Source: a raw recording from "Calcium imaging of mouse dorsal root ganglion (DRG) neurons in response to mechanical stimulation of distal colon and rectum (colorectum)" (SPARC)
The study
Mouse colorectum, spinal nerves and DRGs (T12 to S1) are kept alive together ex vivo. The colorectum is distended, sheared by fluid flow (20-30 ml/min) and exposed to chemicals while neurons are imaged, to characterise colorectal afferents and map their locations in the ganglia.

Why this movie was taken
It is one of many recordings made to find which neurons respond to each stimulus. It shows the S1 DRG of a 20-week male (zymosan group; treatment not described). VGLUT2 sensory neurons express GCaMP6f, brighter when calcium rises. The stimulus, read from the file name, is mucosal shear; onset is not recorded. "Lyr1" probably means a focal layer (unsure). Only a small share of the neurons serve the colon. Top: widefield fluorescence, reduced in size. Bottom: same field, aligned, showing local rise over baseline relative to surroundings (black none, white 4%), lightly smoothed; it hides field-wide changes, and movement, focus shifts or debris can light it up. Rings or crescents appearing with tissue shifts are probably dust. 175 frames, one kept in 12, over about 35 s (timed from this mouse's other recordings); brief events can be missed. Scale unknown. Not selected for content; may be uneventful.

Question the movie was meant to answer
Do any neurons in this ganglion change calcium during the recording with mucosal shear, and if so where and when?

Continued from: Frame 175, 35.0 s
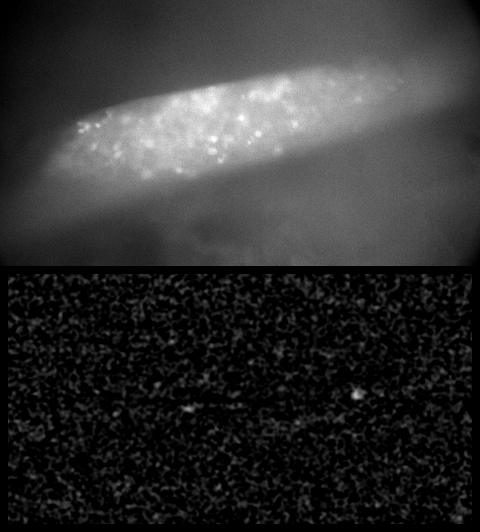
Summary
Sensory neurons in the S1 ganglion send one axon branch to the periphery and another toward the spinal cord. In a shear-sensitive colorectal afferent, deformation of the ending should trigger spikes; those invading the soma let calcium in, and GCaMP6f brightens.

Most neurons showed no detectable change over the 35 s. One small mid-ganglion neuron fired: its calcium rose from about 17.9 s, stayed high from 19.5 to 21.7 s, tapered, dropped near 24 s and was gone by 25.5 s. A second cell near the lower margin, toward one tapering end, probably fired brief bursts at about 5.8 to 6.4, 23.5 to 24.3, 26.6 to 27.0 and 30.4 to 32.4 s and from 34.0 s to the end, with a weaker event at 20.5 to 21.1 s. All these spots lie at one place, and nearby margin did not follow them. Neither cell shows a distinct resting soma, so both are probably dim or out of focus. The recurring arcs were probably dust; they switched rims at about 5.6 and 27.8 s, when the tissue shifted.

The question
Partly answered. One mid-ganglion neuron changed calcium convincingly (above half its peak from 18.3 to 23.7 s), and one lower-margin cell probably did so repeatedly, most strongly at 31 s and from 34 s, with the final decay not seen.

The movie does not show that shear caused any of this. Flow onset is unknown, and no group of neurons joined in. In another shear recording of this ganglion, focused at a different depth, a spot at the mid-ganglion cell's position brightened at about 13.5 to 17.8 s, so its firing is repeatable. A weaker brightening there, amid tissue movement, in a distension recording at that depth (about 2 to 7 s) means it may not be specific to shear. Silence elsewhere does not exclude deep, weak or brief responses, or a shared rise that the map would hide.

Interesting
1. The lower-margin cell appears to fire repeated short bursts, separated by about three seconds late in the recording and strongest at the end. Confidence: moderate that it is one neuron, low for the cause. Refocusing there and imaging every frame, with flow off and on, would test it; tetrodotoxin could help, though some sensory neurons resist it.

2. The mid-ganglion neuron stayed active for about six seconds, whereas GCaMP6f in these somata usually recovers within 1 to 2 s (PMC6513768), and its own last drop took about half a second. Sustained, tapering firing is therefore likelier than slow calcium removal. Confidence: moderate. Evoking known spike numbers by nerve stimulation and comparing the decay would test this.

3. Activity was sparse. That suits S1, which held only 8.3% of the colorectal afferents found in earlier imaging, about a fifth of them mucosal (PMC6513768). It could be shear responses or spontaneous firing, perhaps raised by inflammation if this animal received zymosan. Confidence: low. Time-stamped flow trials with no-flow controls, in zymosan and control mice, would test this; colonic retrograde tracing would show which cells serve the gut.

